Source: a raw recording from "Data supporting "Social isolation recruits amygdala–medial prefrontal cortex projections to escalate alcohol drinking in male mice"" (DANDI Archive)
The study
The authors image neurons of the basolateral amygdala (BLA) or medial prefrontal cortex in male mice, before or during social isolation, and ask how isolation and the BLA-prefrontal pathway affect alcohol drinking and neural responses to alcohol and social contact.

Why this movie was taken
It is one of many sessions, here 15% alcohol versus water before isolation, in freely moving mouse Cohort16-M3-1. The BLA is imaged by one-photon miniscope through a GRIN lens; GCaMP7f brightens when a neuron is active. Left: background-filtered fluorescence. Right: each pixel minus its 25th percentile in this clip, a difference and not dF/F, on a narrow range (-0.6 to +7.2 raw units). The clip runs 0 to 59.7 s, 200 frames about 0.3 s apart, each averaging 3 raw frames. Cue light at 9.8 s (trial 3 of 30) signals about a minute of access to both bottles. Licks: alcohol, 1 at 13.0 s; water, 5 from 18.0 to 18.5 s and 5 from 21.9 to 22.9 s. No motion or bleaching correction was made for this clip, so image shifts can also change the right panel. Scale not recorded; view may be rotated or mirrored. The excerpt was not chosen for its content and may be uneventful.

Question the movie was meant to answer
Does fluorescence of BLA neurons change around the cue and the licks, and if so, in which cells and when?

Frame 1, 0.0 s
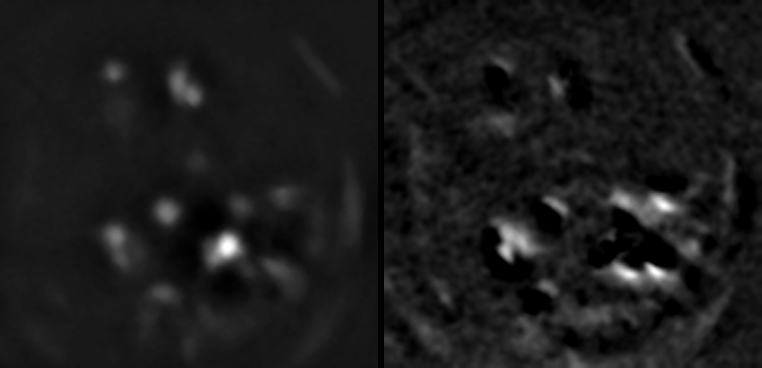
The basolateral amygdala here is a sparse set of GCaMP7f-expressing neurons beneath a GRIN lens. In other work, most BLA cells are glutamatergic projection neurons, held at low firing rates by local interneurons, that combine sensory input with learned value and send it to targets including prefrontal cortex. When such a neuron fires, calcium enters through voltage-gated channels and GCaMP7f brightens within a fraction of a second, then fades over roughly a second, so bursts show better than single spikes. The cue at 9.8 s, one alcohol lick and two water bouts will test whether particular cells respond to expectation, taste or licking.

About ten cell-sized sources are visible, one much brighter than its neighbours. That brightness could reflect more indicator, better focus or higher resting calcium, so it does not by itself show firing. Before the cue, the difference signal mostly forms bright crescents beside dark ones along the edges of the same cells, even at the lens rim. A calcium transient should brighten a cell body as a whole, so the tissue has probably shifted relative to its usual position, perhaps as the mouse moved. Some neurons may also be active, but this frame cannot separate that from displacement.

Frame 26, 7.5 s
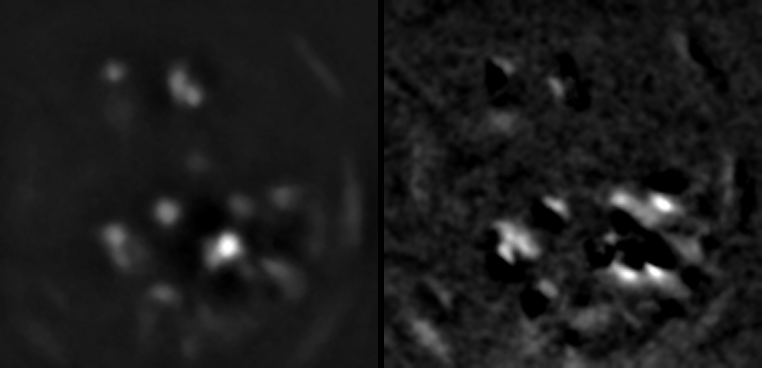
Before the cue, no BLA neuron in view shows a clear calcium transient. Most cell bodies keep nearly the same brightness, so the differences between them look like steady properties (indicator level, focus or resting calcium) rather than bursts of firing. The brightest neuron's core is clipped in the fluorescence view, so its steadiness rests on its flanks and on the lack of a rise in the difference signal. Low activity would fit the strong local inhibition known in the BLA, though single spikes or brief events could go undetected here.

The paired bright and dark cell edges persist, weaken modestly together around 3.6 s, and are back by 5.1 s, strongest near 6.3 s. The streaks at the lens rim weaken and return with them. The isolated cell brightens by about 6% at 3.6 s and dims again, while a small cell beside the brightest neuron dims and recovers in mirror image. Neurons firing independently would not change in step with non-cellular structures, which strengthens the earlier reading: the tissue or focal plane sits slightly displaced and briefly moves part of the way back, perhaps as the mouse moves its head. A shared rise in calcium would brighten whole cell bodies together instead. This is a shifting baseline, and a cue response must exceed it within a cell body.

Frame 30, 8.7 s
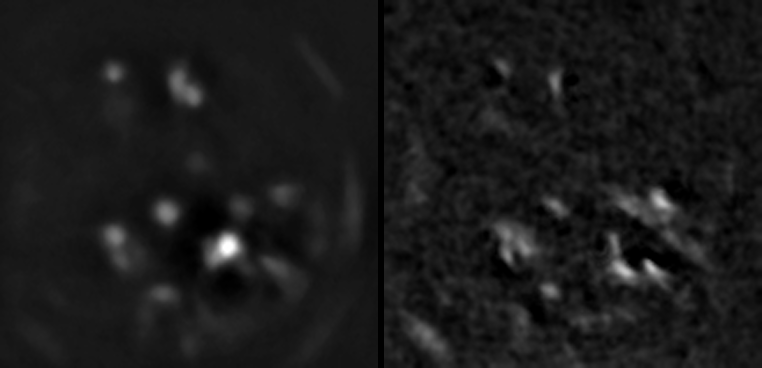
The BLA neurons still show no clear calcium transient about a second before the cue. Instead, the tissue appears to move quickly away from the position it has held, as it began to near 3.6 s. Most cell bodies keep nearly the same brightness, while their bright and dark edges fade together with the streaks at the lens rim. This fading is slight by 8.1 s, pauses, and then most of it happens between 8.4 and 8.7 s.

The isolated cell brightens by about 6% in that last step, which alone could pass for a calcium rise, but the small cell beside the brightest neuron dims by about 5% in the same step. Opposite changes locked to the edge pattern point to a shift or a change of focus. Falling calcium could dim the bright edges but would refill dark ones as deep as these only slightly, and GCaMP7f decay would probably be slower and differ from cell to cell. A quick head or brain movement fits better, though the mouse's behavior is not visible.

Residual edges remain around the brightest neuron and its neighbors, and a patchier signal persists over the cell pair across the field. Incomplete realignment probably explains these, but weak activity there cannot be excluded. Fading just before the cue is not evidence of anticipation.

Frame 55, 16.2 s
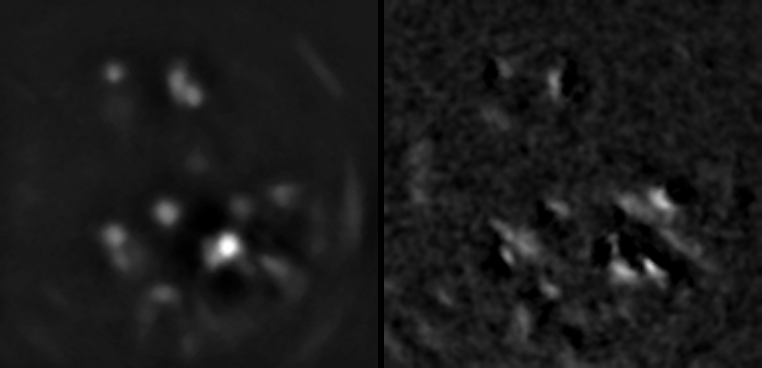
No BLA neuron in view gives a clear calcium response to the cue at 9.8 s or to the single alcohol lick at 13.0 s. Once the changes shared across the field are allowed for, no measurable cell body steps by more than about 3% at either event, which is within its ordinary fluctuation. Weak or brief firing could be missed, and one lick is a small taste stimulus, so this does not show that these cells are insensitive to alcohol.

The isolated cell could mislead: it brightens by nearly 10% between 12.9 and 14.7 s, just after the alcohol lick, and dims again by 16.2 s. However, the small cell beside the brightest neuron dims and recovers over the same interval, and both follow the edge signals of all the other cells. The edges weaken by 11.1 s, strengthen by 12.6 s, before the lick, then fade to their faintest near 15 s and return by 16.2 s. The dark edges shrink along with the bright ones, so tissue movement or a focus change is more likely than either excitation or inhibition by the lick. At 16.2 s, stronger dark flanks beside several separated cells again indicate displacement. The patchy signal over the cell pair largely follows this cycle, weakening the earlier possibility of independent activity there.

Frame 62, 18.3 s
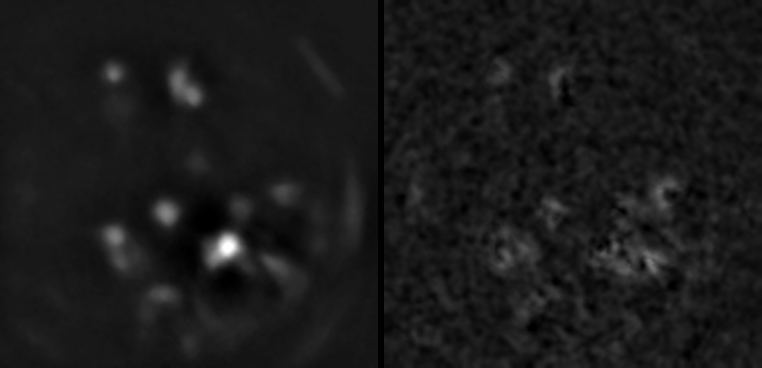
The BLA neurons show no clear calcium transient as the first water bout begins at 18.0 s. At 18.3 s most cell bodies look as they did before the licks. The isolated cell has brightened by nearly 10% since 17.4 s, but two thirds of that rise is complete by 17.7 s, before the first lick, and the small cell beside the brightest neuron dims in step. This is only about 0.3 s into the bout, so a GCaMP7f response could still be building; the frames after the bout will be a better test.

The main change is mechanical and precedes the licks. Paired bright and dark cell edges persist, are strong again at 17.4 s, then largely collapse together by 17.7 s. Such a fast, shared loss, including the dark flanks, fits tissue movement better than neurons falling silent. The mouse may have steadied its head at the spout, but its behavior is not visible.

What remains by 18.3 s is faint, mottled signal over the brightest neuron and a partial rim around a neighbor. Neither fills a cell body, so small residual shifts or focus changes are likelier than firing, though weak activity remains possible.

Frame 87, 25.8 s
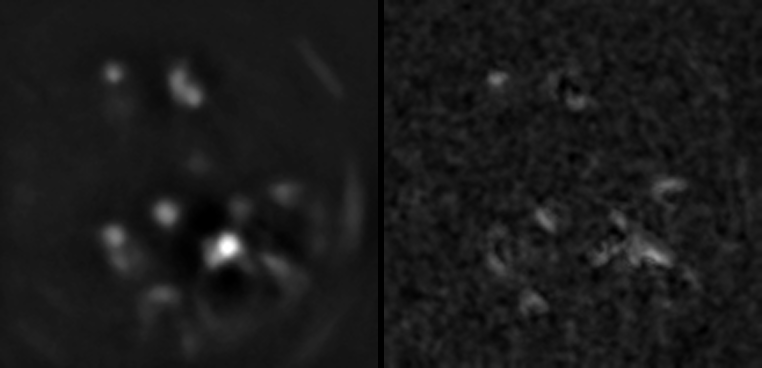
The BLA neurons still show no clear calcium transient during or after either water bout. Most cell bodies hold their brightness past the end of the second bout at 22.9 s, extending the test left open at 18.3 s, and none steps by more than about 3% at either bout onset once field-wide shifts are allowed for. Weak or brief firing could still be missed.

Similar patches flank the brightest neuron at 19.5 and 24.6 s, about 1 and 1.7 s after the bouts, which could suggest a repeated lick response. However, the same pattern also appears at 20.1 s between the bouts and at 22.5 s during the second one, so it is not locked to the end of licking. It resembles, more faintly, the edges seen before the cue, and it gives way to edges of the opposite polarity at 23.1 to 23.4 s and again at 25.5 to 25.8 s. Tissue moving back and forth by a small fraction of a cell's width, perhaps with head or licking movements, explains this better.

By 25.8 s the isolated cell near the cell pair looks like a candidate responder, but its signal sits off-center on the cell body and its rise again follows the field-wide change. Several neurons brighten along one edge while those across the field brighten along the opposite edge, so the tissue may be rotating, deforming or changing focus as well as sliding.

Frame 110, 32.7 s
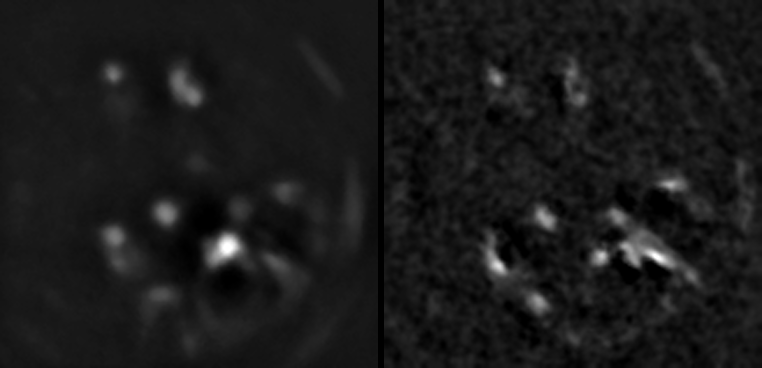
The BLA neurons still show no clear calcium transient, now several seconds after the last recorded lick at 22.9 s. Most cell bodies keep nearly the same brightness, while their edge signals strengthen at 27.0 s, weaken, partly recover by 30.3 s, fade across the field at 31.5 s and are strongest at 32.7 s. At 31.8 s the tissue briefly swings past its usual position: the pair and the isolated cell darken along their upper edges and the cells around the brightest neuron faintly show the polarity they had before the cue. It is back by 32.1 s. Deep dark flanks and some lens-rim streaks accompany the rise at 32.7 s, so renewed tissue displacement explains it better than synchronous firing. Because these shifts continue without recorded licks, licking cannot be their only cause; head movement is a plausible one.

The isolated cell near the cell pair fades and returns with the others, weakening its case as a responder. A compact patch on one flank of the brightest neuron and a streak along its elongated neighbor outlast the fade at 31.5 s in weaker form, but both break up at 31.8 s and return with the other edges by 32.1 s. An active cell should not lose and regain its signal with the field in 0.3 s steps, so shift or focus change beside such a bright cell is likelier.

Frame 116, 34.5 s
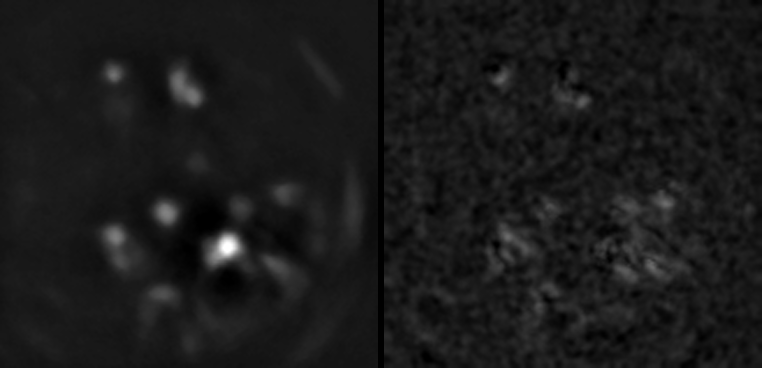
The BLA neurons still show no clear calcium transient; instead, the tissue holds a displaced position for just over a second and then returns close to its usual one. Cell bodies keep nearly the same brightness throughout. Their bright edges and deep dark flanks stay strong from 32.7 to 33.9 s, then mostly collapse by 34.2 s together with the lens-rim streaks. GCaMP7f signals would be expected to fade more gradually and at different rates in different cells, so this plateau and sudden shared loss fit a held posture followed by a quick head or brain movement, though the mouse's behavior is not visible.

The patch beside the brightest neuron and the streak along its elongated neighbor are faint at 34.2 s and reduced to mottling by 34.5 s, weakening the case for activity there. The isolated cell and the cell pair now have dark upper edges and faint bright lower ones, so the tissue has probably settled slightly off its usual position in another direction.

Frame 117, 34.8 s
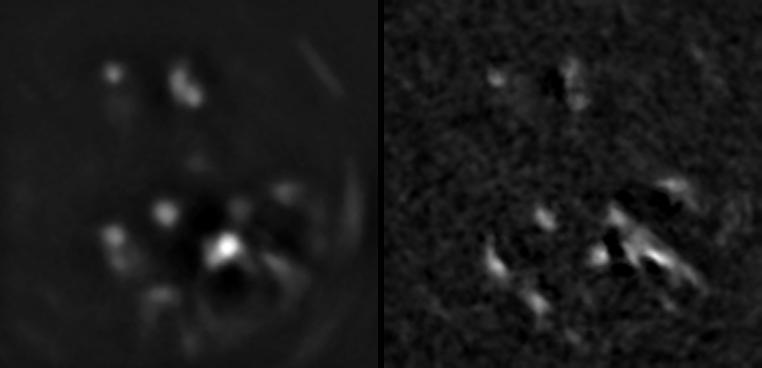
The BLA neurons have moved again rather than fired. Within 0.3 s, bright edges and deep dark flanks return around nearly every cell near the brightest neuron, and faintly at the isolated cell and the cell pair, while cell bodies keep nearly the same brightness. GCaMP7f can rise this fast, and in this background-filtered view a brightening cell would carve a faint, even halo around itself, but not one-sided dark flanks nearly as deep as the bright edges. The near-alignment at 34.2 to 34.5 s was therefore a brief pause, not the settling I suggested.

The shift is uneven. The cell pair brightens on one side, several cells across the field brighten on the opposite side, and the brightest neuron gains signal on two flanks while its core darkens. Tissue rotation or stretch, a focus change, or motion smeared across the averaged frames could each contribute. The elongated neighbor shows the strongest streak, but it follows one edge beside a dark gap, so activity there is possible but unsupported.

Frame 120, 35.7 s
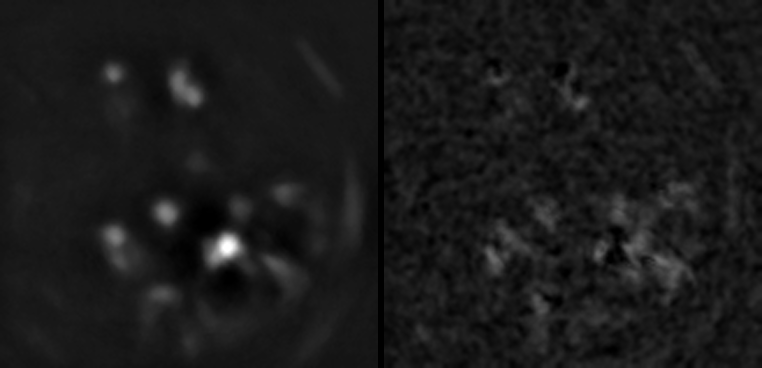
The BLA neurons still show no clear calcium transient; the tissue makes a displacement of about a second and returns. Bright edges and deep dark flanks peak together at 35.1 s, weaken at 35.4 s and are mostly gone by 35.7 s, while the cell bodies keep nearly the same brightness. A rise and fall this brief could pass for a GCaMP7f event in a single-cell trace, but the dark flanks and the shared timing across cells point to movement, probably of the head.

The streak along the elongated neighbor outlasts most dark flanks at 35.4 s, then falls to mottling with the other edges, further weakening the case for activity there. The isolated cell and the cell pair again have dark upper edges and faint bright lower ones, as at 34.5 s. The tissue therefore seems to revisit that position, so I may have dismissed it too firmly as only a brief pause. The brightest neuron's core stays dark between faint flanks, probably from residual shift or defocus rather than inhibition.

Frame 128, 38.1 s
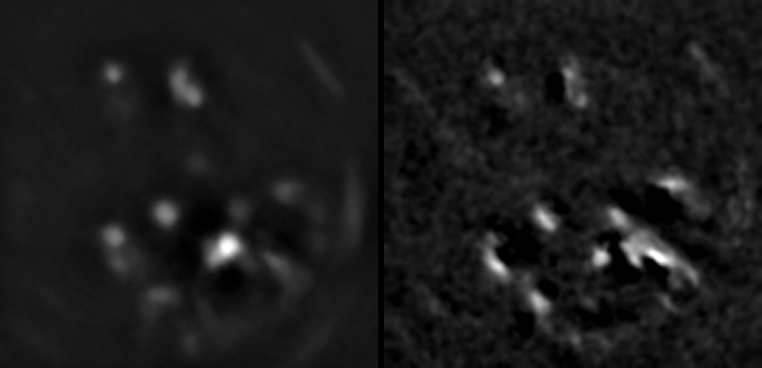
The BLA neurons still show no clear calcium transient; the tissue swings briefly to the far side of its usual position and then moves away in the other direction. At 36.3 s, for about one frame, the isolated cell and the cell pair have dark upper edges, the rim streaks brighten, and the cells near the brightest neuron faintly recover the polarity they had before the cue. The edges switch back by 36.6 s and fade to mottling by 37.2 s. They then return across most cells from 37.5 s and deepen through 38.1 s, with wide dark flanks around the brightest neuron and its neighbors. The cell bodies keep nearly the same brightness, and calcium entry would not produce one-sided gaps this dark, so further head or brain movements are likely. This last shift builds over about 0.9 s, more gradually than the jump at 34.8 s, and no licks are recorded nearby.

Two cells deserve caution. The streak along the elongated neighbor persists faintly at 37.2 s, but at 36.3 s it gave way to signal along its former dark side, which an active cell should not do. The isolated cell's signal at 38.1 s sits almost over its body, but it strengthens with the field-wide shift, so a focus change or displacement is likelier than firing.

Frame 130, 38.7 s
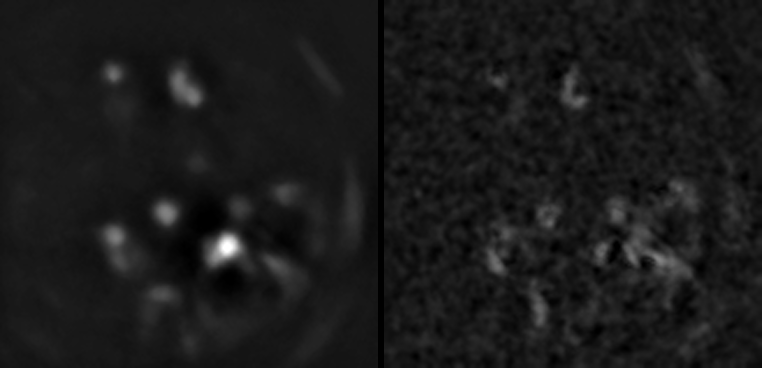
The BLA neurons still show no clear calcium transient; the tissue slides back toward its usual position over about 0.6 s. Bright edges and dark flanks are clearly weaker by 38.4 s and mostly gone by 38.7 s, while the cell bodies keep nearly the same brightness. This stepwise fade could resemble GCaMP7f decay in a single-cell trace, but falling calcium would refill only a faint halo, not dark gaps this deep on one side of the cells, so a brief head or brain movement remains likelier.

The isolated cell's signal, which sat almost over its body at 38.1 s, nearly vanishes with the others, weakening its case as a responder. The streak along the elongated neighbor fades too but remains faintly visible, so weak activity there is not excluded. Faint signal now covers the round neuron and the small cell near the brightest one without strong dark partners. Synchronous weak activity is possible, but because the subtracted baseline is a low percentile, cells that shift often can stay slightly above it without firing.

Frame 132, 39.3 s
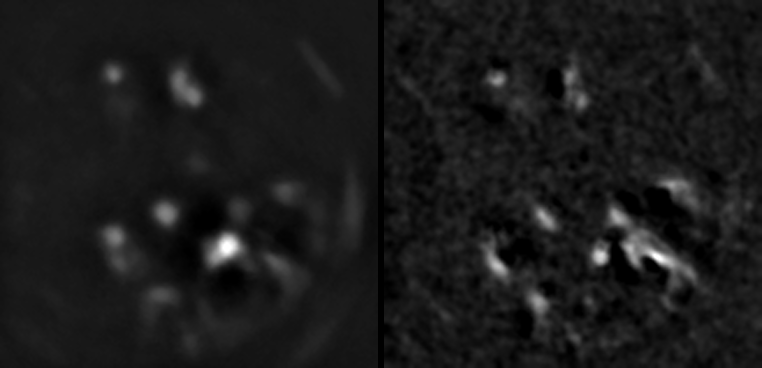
The BLA neurons still show no clear calcium transient; the tissue moves off its usual position again after about 0.3 to 0.6 s near it. The shift starts weakly at 39.0 s, when faint signals gather onto cell edges, and most of it arrives by 39.3 s, with deep dark flanks around the brightest neuron and its neighbors and beside the cell pair. Cell bodies keep nearly the same brightness, so a head or brain movement remains likelier than synchronous firing. One lens-rim streak strengthens with the cell edges while another stays faint, so the tissue may be moving unevenly or relative to the lens.

The faint signal over the round neuron and the small cell at 38.7 s narrows to one-sided streaks, weakening the case for synchronous weak activity there. The elongated neighbor's streak and the compact patch beside the brightest neuron grow before dark flanks deepen, so weak activity is not excluded, but both sharpen with the field-wide shift.

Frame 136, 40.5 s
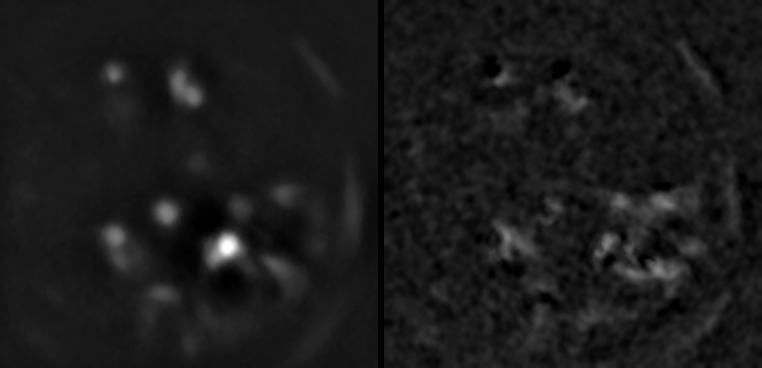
The BLA neurons still show no clear calcium transient; the tissue holds its displaced position through 39.6 s, returns most of the way by 39.9 s, and then shifts in another direction by 40.5 s. The cell bodies keep nearly the same brightness while dark flanks and bright edges collapse together within about 0.3 s, which fits a head or brain movement better than GCaMP7f decay. A slight rebound at 40.2 s restores the same edges, so the return is not smooth.

By 40.5 s the isolated cell and the cell pair have dark upper edges and faint bright lower ones, and the lens-rim streaks reappear. The field now resembles 36.3 s and, more weakly, the first seconds of the clip, so this looks like another short swing part of the way back toward the starting arrangement rather than a separate resting posture. The elongated neighbor's streak, which survived the collapse, gives way to signal nearer its former dark gap. An active cell should brighten in place rather than switch edges, so the case for activity there weakens further.

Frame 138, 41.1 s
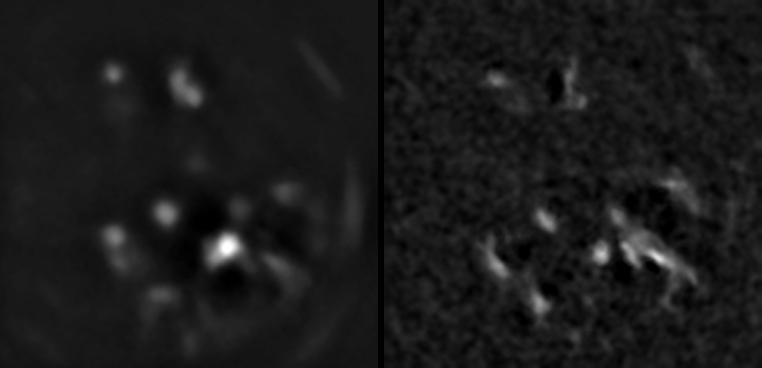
The BLA neurons still show no clear calcium transient; the tissue swings from the recurring position seen at 40.5 s back toward the displaced one of 38.1 and 39.3 s. At 40.8 s the signals around the brightest neuron and its neighbors are soft and mixed, as expected if the tissue is passing near its usual position. By 41.1 s they have sharpened into compact edge streaks beside deep dark gaps. The cell bodies keep nearly the same brightness, so a head or brain movement remains likelier than synchronous firing.

The elongated neighbor's streak returns with its dark gap, and this edge-switching further weakens the case for activity there. The isolated cell exchanges its dark upper edge for signal over its body, but does so with the field-wide shift. The patch flanking the brightest neuron persists throughout, so weak activity there is not excluded.

The lens-rim streaks fade as cell edges strengthen, so I was wrong to treat them as a general marker of displacement; they probably depend on its direction.

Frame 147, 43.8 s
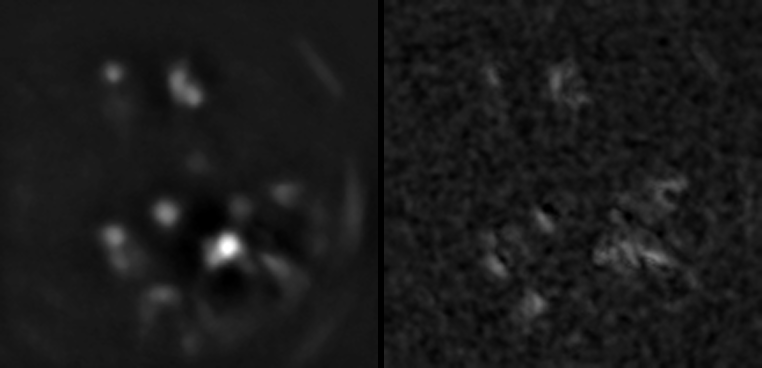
The BLA neurons still show no clear calcium transient; the tissue returns quickly toward its usual position and then stays near it for about 2.4 s, one of the steadier stretches so far. Most of the return takes 0.3 s: by 41.4 s the deep dark flanks are nearly gone and the bright edges much weaker, while the cell bodies keep nearly the same brightness. Edge signals dip at 42.0 s, recover slightly by 42.6 s and fade again by 43.8 s, so small head or brain movements probably continue.

The patch flanking the brightest neuron breaks into mottling as the tissue realigns, which weakens the case for activity there. The elongated neighbor's streak persists without its dark gap, so weak activity is not excluded. However, faint signal also remains over the cell pair and several other cells, as expected if the low-percentile baseline leaves often-shifting cells slightly positive. At 43.8 s, a small dark edge beside the round neuron suggests alignment is still imperfect.

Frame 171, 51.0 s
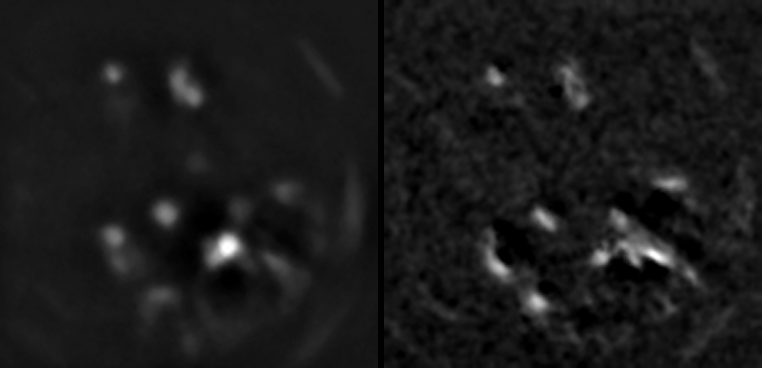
The BLA neurons still show no clear calcium transient, now almost half a minute after the last recorded lick. The tissue stays near its usual position until about 48.0 s, then moves away in steps. Edge signals rise slightly at 45.0 s, soften at 46.2 s, strengthen by 48.6 s, ease slightly at 49.2 to 49.8 s and are strongest at 51.0 s. Most of that last rise happens within 0.3 s, from 50.7 to 51.0 s. By then, deep dark flanks surround the brightest neuron and many of its neighbors, while cell bodies keep nearly the same brightness, so renewed head or brain movement is likelier than synchronous firing.

The elongated neighbor's streak rises and falls with other cells' edges, further weakening the case for activity there. The arch-shaped cell shows a faint patch at 47.4 s while most edges are weak, but its body is no brighter than in neighboring frames and a lens-rim streak strengthens then too. By 51.0 s the cell's signal is a compact patch beside a dark edge, so displacement is likelier than activity.

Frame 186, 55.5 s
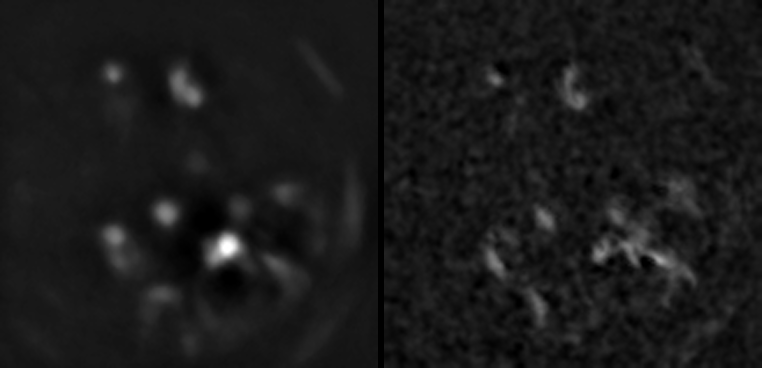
The BLA neurons still show no clear calcium transient; the tissue stays displaced for at least 3.6 s, unsteadily, then returns most of the way to its usual position. This is longer than the holds since the licks, though shorter than the opening one before the cue. Bright edges and deep dark flanks persist from 51.0 to 54.6 s, easing most at 52.8 s and deepening again by 53.7 to 54.3 s, while cell bodies keep nearly the same brightness. Most of the return takes 0.3 s, between 54.6 and 54.9 s, and by 55.5 s the edges are faint across the field. Sustained firing could keep GCaMP7f bright this long, but would not be expected to end in every cell at once or to cut such deep one-sided gaps, so a held, slightly unsteady head posture is likelier.

The arch-shaped cell's compact patch stretches into a streak by 53.4 s and fades with the other edges, further weakening the case for activity there. The elongated neighbor's streak also drops sharply. Faint signals remaining over several cells, mostly without strong dark partners, probably reflect the low-percentile baseline and incomplete realignment, though weak activity is not excluded.

